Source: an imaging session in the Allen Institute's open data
# A repeated picture sets the level of inhibitory activity in mouse visual cortex

A picture flashed for a quarter of a second gives the inhibitory neurons of visual cortex a brief kick. In this mouse, a repeating picture also moved most of the inhibitory population to a new standing level, which held through the blank gaps between flashes. One picture raised that level and another lowered it, although the two evoked nearly the same brief peak when they first appeared. The cells' fluorescence took seconds to settle, but their firing probably shifted within the first two flashes.

The same cells also rose and fell together in slow, unprompted swells, while a small, mostly deep, strongly visual minority moved the other way. Whether the mouse was working left little mark on any of this. The animal gave up before the hour was half over, and the circuit carried on much as before.

## The circuit and the experiment

Cortical inhibitory neurons fall into a few families, known from other work. Parvalbumin cells inhibit the cell bodies of excitatory neurons, and somatostatin cells inhibit their dendrites. VIP cells mainly inhibit somatostatin cells, which inhibit them in return. Layer 1, just under the surface, holds neurogliaform and related cells. More activity among inhibitory cells therefore need not mean more inhibition of excitatory cells. The families differ in their visual responses, and their subtypes differ in how they follow brain state (Bugeon et al., 2022, Nature).

This five-month-old female mouse carried the calcium indicator jGCaMP8s in inhibitory neurons of all families. The Allen Institute imaged a 400 µm square of her primary visual cortex at eight depths, from 34 to 318 µm, about 9.5 times a second. The account rests on 490 cells, leaving out those that drifted or appeared in two planes. Their families are unknown, so every family name attached to them below is a guess. Activity is given as percent change from a cell's own average fluorescence, and ± marks a standard error. Fluorescence outlasts firing, so where timing matters, firing is also estimated by allowing for that decay.

The mouse was in training on a change-detection task with eight natural pictures. A picture appeared for 250 ms every 750 ms, typically twelve times, and was then replaced. Licking at the change earned water. For 27 minutes she caught 57 of 124 changes and licked at 3 of 17 sham changes. After that she caught 1 of 191. She ran for 97% of the session, averaging 14 cm/s while working and 19 cm/s afterwards, so everything here describes the cortex of a moving animal. The cells began to brighten about 35 ms after the logged flash onset, as expected if the clocks agree.

## The level depends on the picture

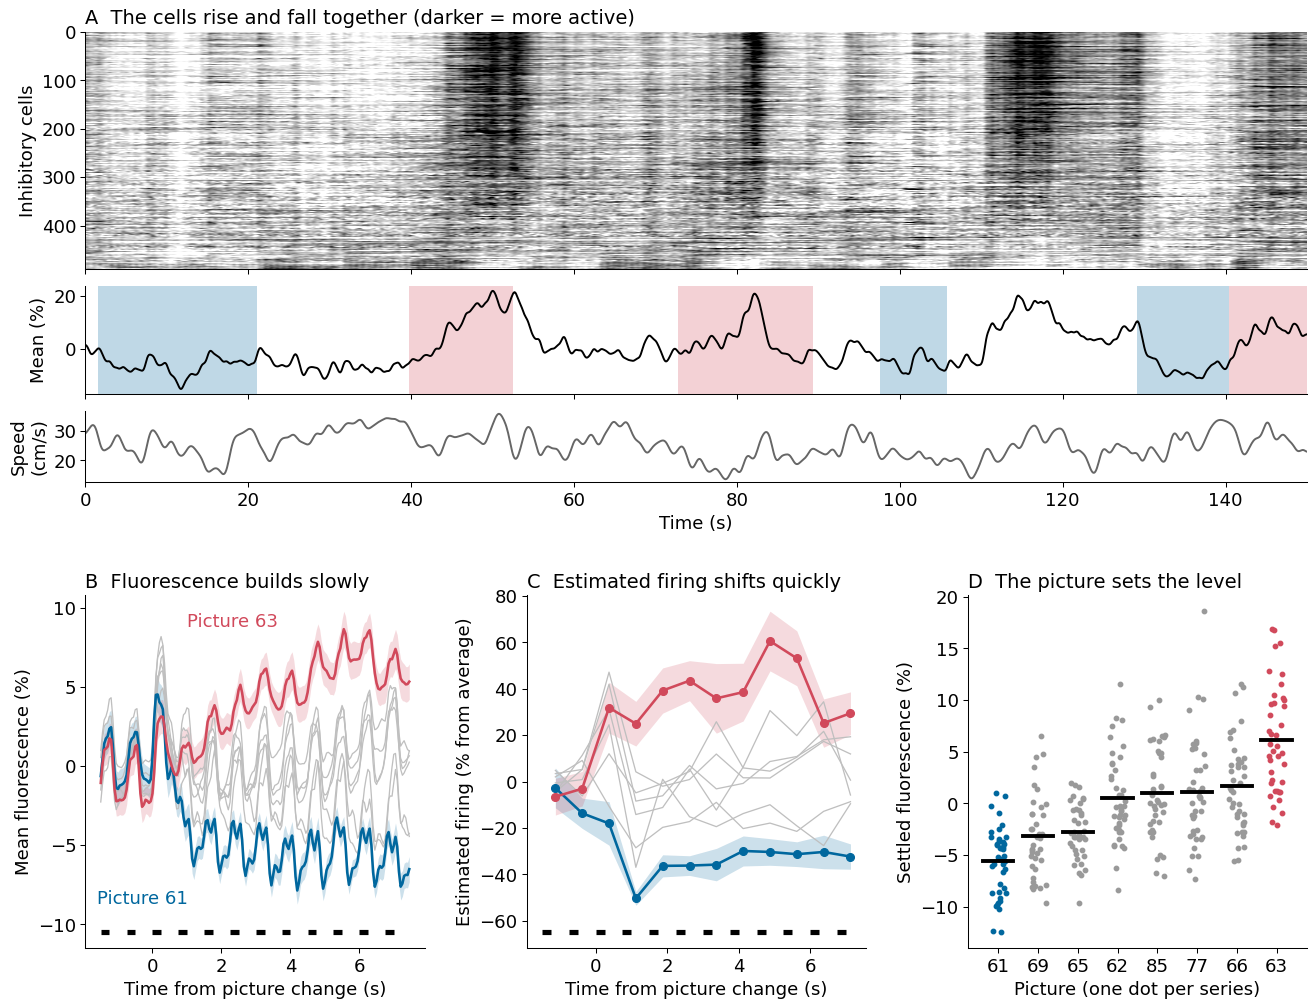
*Figure 1. A: all cells over 150 seconds chosen to include both pictures, ordered by how closely they follow the shared swell. Red shading marks picture 63 and blue marks picture 61. B: the population's fluorescence after a change to each picture; black bars are flashes. C: its estimated firing, averaged over each flash and the following gap. D: its fluorescence from the fifth flash onwards.*

Under the picture numbered 63 in the Institute's set, the population settled 6.1 ± 0.8% above its average. Under picture 61, the other extreme, it settled 5.7 ± 0.5% below. That gap of about 12 points compares with a swing of 4.8 points from trough to peak of an ordinary flash cycle. Fluorescence favours sustained signals, however, and in estimated firing the gap and the swing were about equal. Picture identity accounted for 41% of the variation in level across 320 series of repeats, against at most 8% with shuffled labels. Of all cells, 85% were more active under picture 63 than under picture 61, and 45% were most active under picture 63, where an even split would give 12.5%.

The first peak of fluorescence gave no warning of this. These two pictures evoked the two weakest initial responses of the eight, 4.8% and 5.0%. Fluorescence then fell to the low level in about 1.5 seconds and climbed to the high one in about 5 seconds.

Much of that delay is probably calcium building up and clearing. When the pictures stopped, a group of strongly visual cells faded with a time constant of about 1.2 seconds, and a decay this slow turns a step in firing into a ramp. Estimated firing showed about 70% of the gap during the first flash and the blank after it, and all of it by the second. It settled about 40% above average under picture 63 and 28% below under picture 61. A smaller true build-up may remain, as cortical interneurons can gain or lose responsiveness during sustained stimulation (Heintz et al., 2022, Nature Communications).

The mouse ran at similar speeds under the two pictures, 18 and 17 cm/s, and allowing for speed left the gap intact. The eight levels were much the same before and after she quit (correlation 0.93). The neuropil, the mesh of fibres around the cells, showed the effect too, but subtracting its light in full still left a gap of 8 points. One observation does point towards arousal. Even after quitting, the mouse briefly slowed when certain pictures appeared, and the three that slowed her most were the three with the lowest levels.

A possible mechanism is a shift in the balance between cells that a picture drives and cells that it suppresses. VIP cells are known to favour weak stimuli and somatostatin cells strong ones (Millman et al., 2020, eLife). Picture 63 may offer little contrast to this patch of cortex and so release the suppressed cells. That is a guess, because neither the pictures nor the pupil could be examined.

## The old picture lingers, probably mostly as calcium

The pictures differed in which cells they lit as well as in overall level. About 400 ms into the blank gap, the pattern of fluorescence across cells identified the repeating picture on all 3,521 held-out flashes. Twenty cells drawn at random gave the right answer 68% of the time.

The pattern also outlived a change of picture. It fell to 43% of its strength 1.4 seconds after the change, to about a fifth at 3.6 seconds and to 8% at 7.4 seconds. At that last point, ten flashes into the new picture, the cells still identified the old one on 29% of trials, where guessing would give about one in seven. They could not identify the picture that would come next (13%), so the order of the pictures does not explain the trace.

Such a trace might seem to give the cortex something to compare the next picture with. In estimated firing, however, the old pattern dropped to about a tenth of its strength as soon as the new picture arrived, and by the tenth flash it identified the old picture little better than chance. Identification during the gap was also just as good after the mouse stopped working. Slow clearance of calcium from cell bodies is the simplest explanation for most of the trace, though a faint after-effect on firing remains possible.

## Nine cells in ten share one slow swell

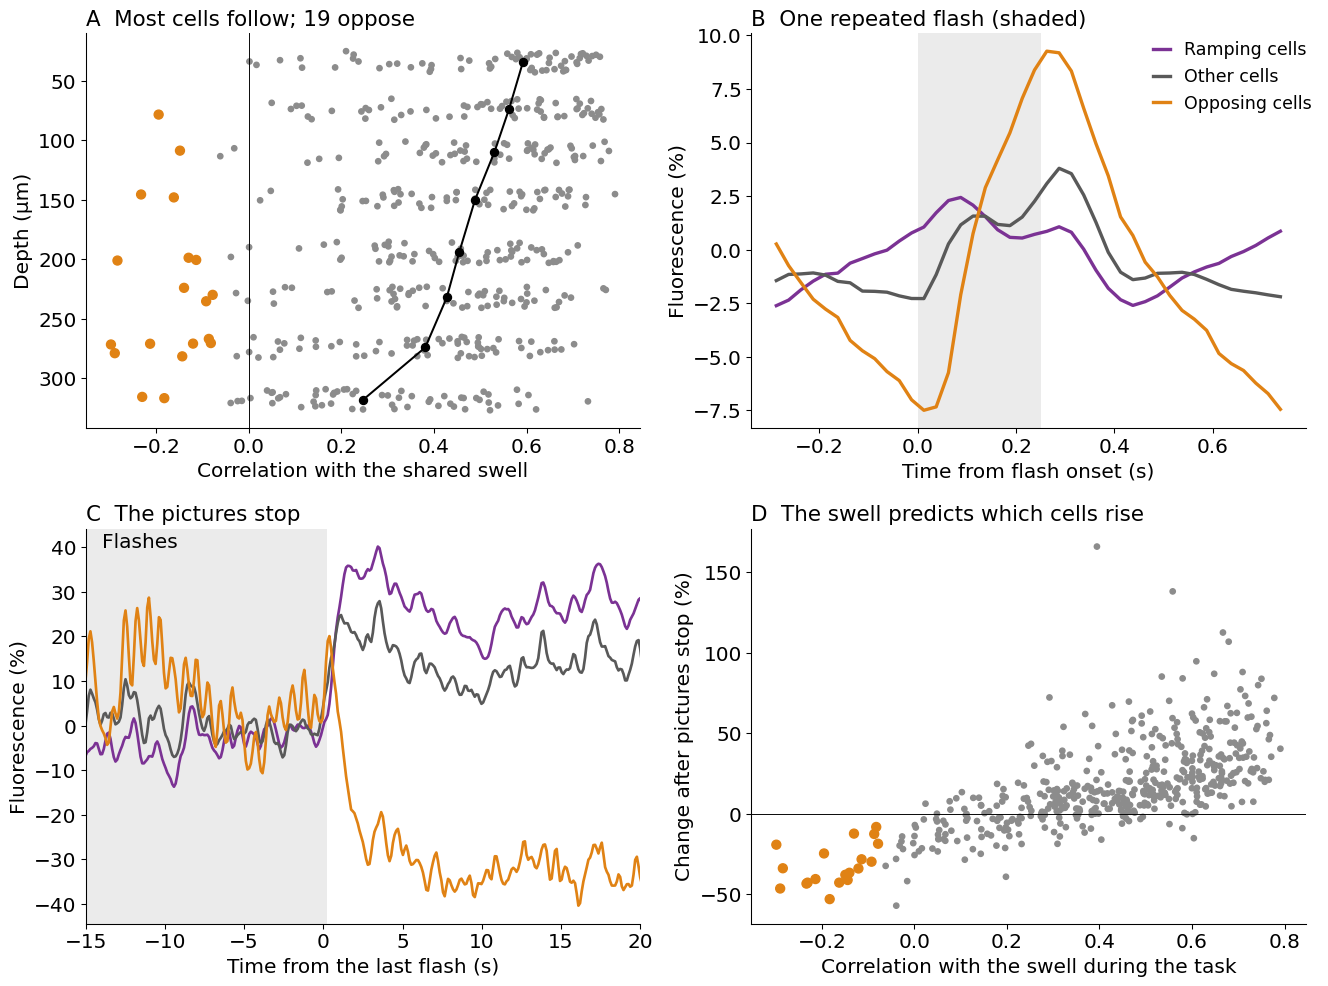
*Figure 2. A: each cell's link to the shared swell, with the median at each depth. B: the average flash cycle in three groups; ramping cells are those that brighten before a flash. C: the same groups at the end of the task. D: each cell's change at that moment.*

Even with one picture repeating, the population wandered between about 8% below and 10% above its expected level. A single shared swell carried 23% of the cells' flash-to-flash variability, and the next largest pattern only 4%. It drew in 444 of the 490 cells, and its fluorescence faded with a time constant of about 4 seconds. Cells kept their place in it after the mouse quit (correlation 0.94 between the two periods).

Its hold weakened with depth, from a median correlation of 0.59 at 34 µm to 0.25 at 318 µm. That fall depends heavily on how much neuropil light is removed. Even with none removed, though, the swell was nearly twice as large in the top three planes as in the deepest two.

Running speed and licking together predicted no more than 3% of the swell. With all neuropil light subtracted, it still carried 17% of the variability. It lifted the baseline and left the flash response almost unchanged, at 2.9% in the lowest fifth of states and 3.1% in the highest.

The pictures partly acted through this same pattern. Cells that followed the swell closely tended to be those that picture 63 raised (correlation 0.50), and about a quarter of the differences between pictures lay along it.

A slow signal that is strongest near the surface suggests input arriving in layer 1, such as acetylcholine or feedback from other cortical areas. Arousal remains a good candidate, since it can vary in an animal that hardly stops running, though shifts of gaze could not be ruled out. The pictures and this signal would then be pushing on the same cells.

## Nineteen cells go the other way

At one end of a continuous range, nineteen cells, 4% of the sample, dimmed when the rest brightened; chance would give two or three. Seventeen lay at 150 µm or deeper, and none lay in the top plane. In about two-thirds of them the dimming showed only once light from the brightening neuropil was removed, so their exact number is uncertain. Nearly all kept their sign under a milder correction, and cells that opposed the swell before the mouse quit mostly did so afterwards too.

These opposing cells were unusually visual. Their fluorescence climbed throughout each flash and swung by a median of 17%, against 6% in the swell's followers. Their depth, sustained responses and opposition to the majority would fit somatostatin cells locked in mutual inhibition with VIP cells.

Two results limit that reading. The opposition was modest (correlation −0.35 at its strongest), and which camp moved first could not be settled. As a group, the opposing cells were also below their average under both picture 63 and picture 61. Their withdrawal could help to explain the high level, but they are unlikely to be what imposes the low one.

## Without pictures, the two camps part

The recording included only about 20 seconds without pictures at each end of the task. When the last flash ended, the population rose by 17% and stayed high, a larger rise than in any equally long stretch of the task. Running speed held at 17 cm/s. The top three planes rose by 26 to 31%, and the deepest did not rise at all. All 19 opposing cells fell, by 32% on average. A cell's link to the swell during the task predicted its change well (correlation 0.75). The end of stimulation thus looked like an extreme swell.

Only half of this appeared in the blank period before the task. The opposing cells were again low, by 34%, but the followers were just 1% above their early task level. Silence in the minority is therefore not enough to lift the majority. The final rise was also a single event that followed picture 63 and began before the next flash was due, so that picture, a startle or a chance swell may have contributed.

What the two blank periods shared was the minority's dependence on pictures. Without them, its estimated firing was about a tenth of that during the task. The little light that remained rose and fell with the majority (correlation +0.77), but it closely tracked the surrounding neuropil and so says little about how the two camps interact.

## Depth matters more than sideways distance

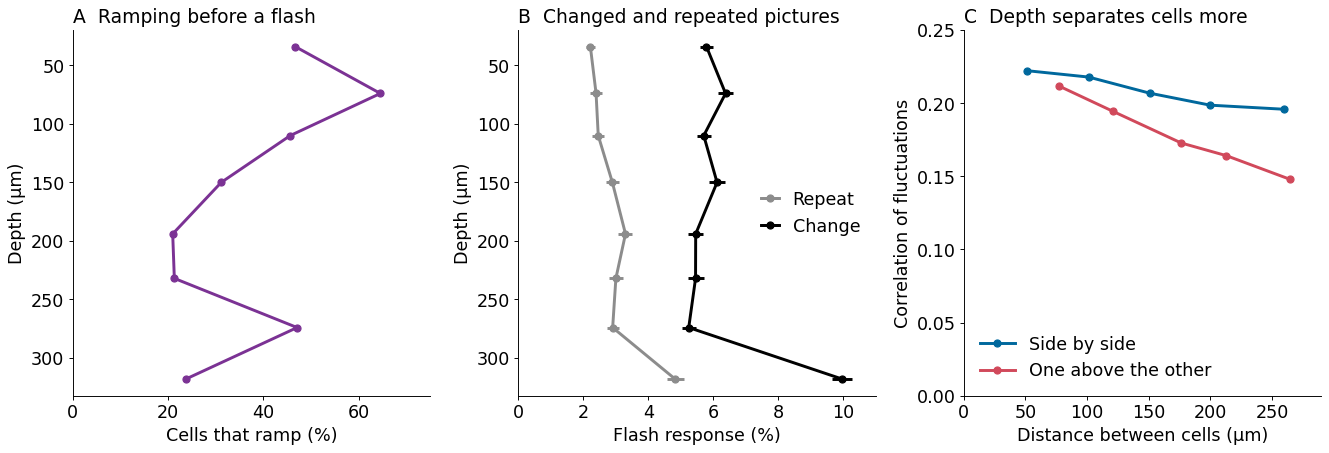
*Figure 3. A: the share of cells that brighten late in the blank gap. B: responses to changed and repeated pictures. C: how closely pairs of cells fluctuate together once the average picture response is set aside.*

In the last quarter second before a flash, 38% of cells were already brightening. These ramping cells made up 53% of the top three planes and 29% of those below. A second peak at 274 µm is less certain, because the neuropil there also ramped. Ramping between familiar pictures is a known habit of VIP cells (Garrett et al., 2020, eLife). Here it was no weaker after the mouse quit, which favours recovery from suppression, or passive timing, over anticipation of reward.

A changed picture evoked twice the response of a repeated one, 6.2% against 3.0%. Nearly half the cells (47%) clearly responded more to the change, and only one clearly responded less. The ratio was about 2.6 in the top two planes and 1.7 to 1.8 between 194 and 274 µm. The largest responses came at 318 µm, near the layer that receives most input from the thalamus. Adaptation of the inputs to the repeated picture is the simplest explanation. These fast responses were the ones most open to contamination: subtracting all neuropil light halved them, though the advantage for changes remained.

Neighbours within 100 µm in one plane fluctuated together with a correlation of 0.22. At about 240 µm apart sideways the figure was still 0.20, but at the same distance vertically it was 0.15. Similarity of picture preference showed the same trend, at 0.28, 0.26 and 0.15, though largely because the deepest cells agreed little even with one another. At this scale depth separated the inhibitory cells modestly more than sideways distance did, probably because both the mix of families and their inputs change with depth. Poorer optics in the deep planes may add to the difference.

## The visual response does not foretell the lick

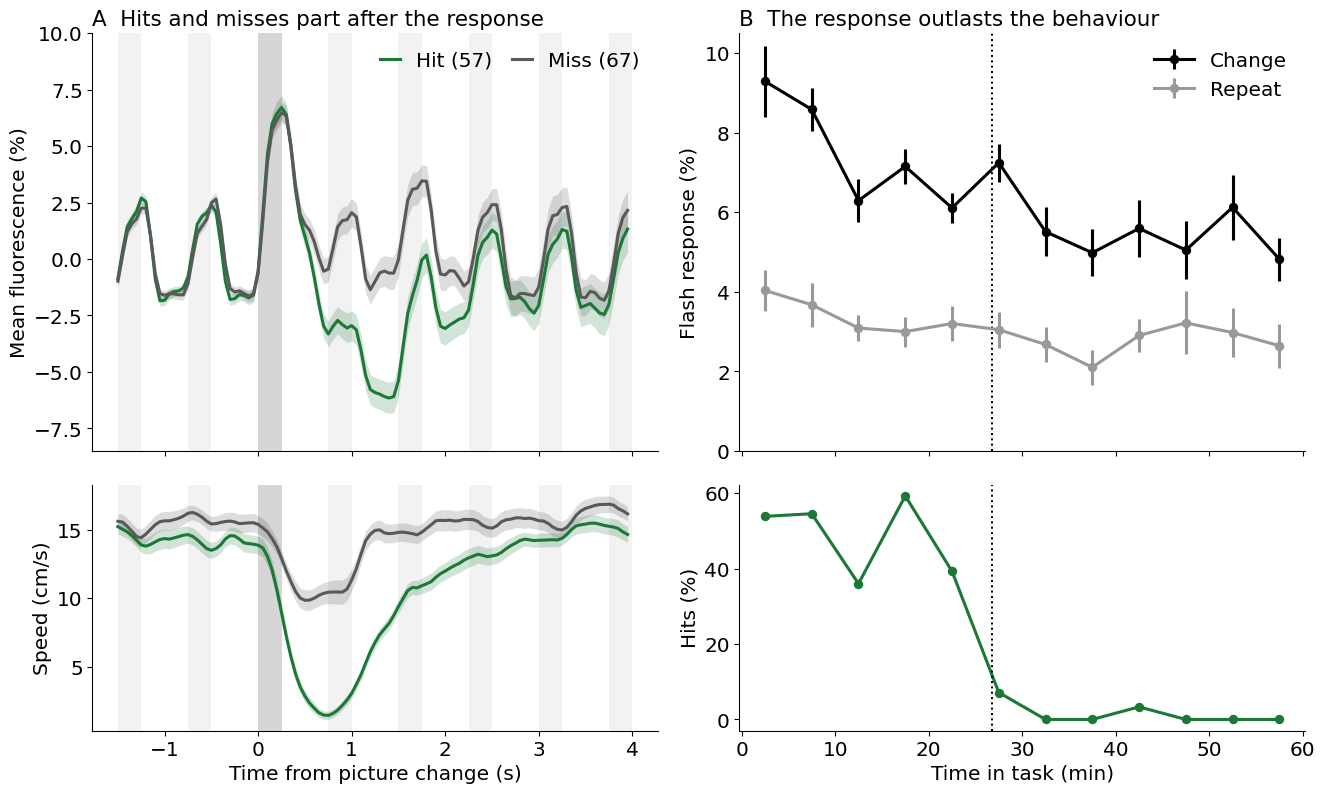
*Figure 4. A: population activity and running around changes caught and missed while the mouse was working. B: responses and performance over the hour; the dotted line marks when she quit.*

The cells responded equally to changes that the mouse caught and to those she missed, 7.4 ± 0.4% against 7.1 ± 0.3%. The state of the swell beforehand did not predict the outcome either. On 21 of the 67 misses she slowed and licked just too late, so she had probably noticed the change, but leaving these out made no difference.

The change response did shrink over the hour, from 8.9% in the first ten minutes to about 5.3% in the last thirty. It showed no step when she quit, measuring 6.5% in the eight minutes before and 6.3% in the eight minutes after. Gradual habituation fits this better than a switch of attention, though slow drift of the tissue could contribute.

Hits and misses parted only as the mouse stopped to lick. About a second after a caught change, the population lay 4.2 ± 0.9 points lower than after a missed change to the same picture. The difference was negative in 88% of cells, and only two cells clearly rose. This contrasts with the widespread excitation of VIP cells by reward reported in an auditory task (Szadai et al., 2022, eLife). Halts without licking brought a dip of similar size, about 4 points, but it ended sooner, as did the halt. Stopping, licking and drinking came together, so a specific effect of reward is unproven.

## What this suggests about the circuit

In this one mouse, the upper inhibitory network carried both brief and standing signals. Fast responses marked each flash and doubled at a change. Beneath them, a standing level depended on which picture was repeating and on a shared swell that running barely explained. If other animals show the same, the brief peak after a flash is a poor guide to what a stimulus does to the overall activity of inhibitory cells. Whether a high level restrains the excitatory cells or releases them depends on which families carry it, and that remains to be learned.

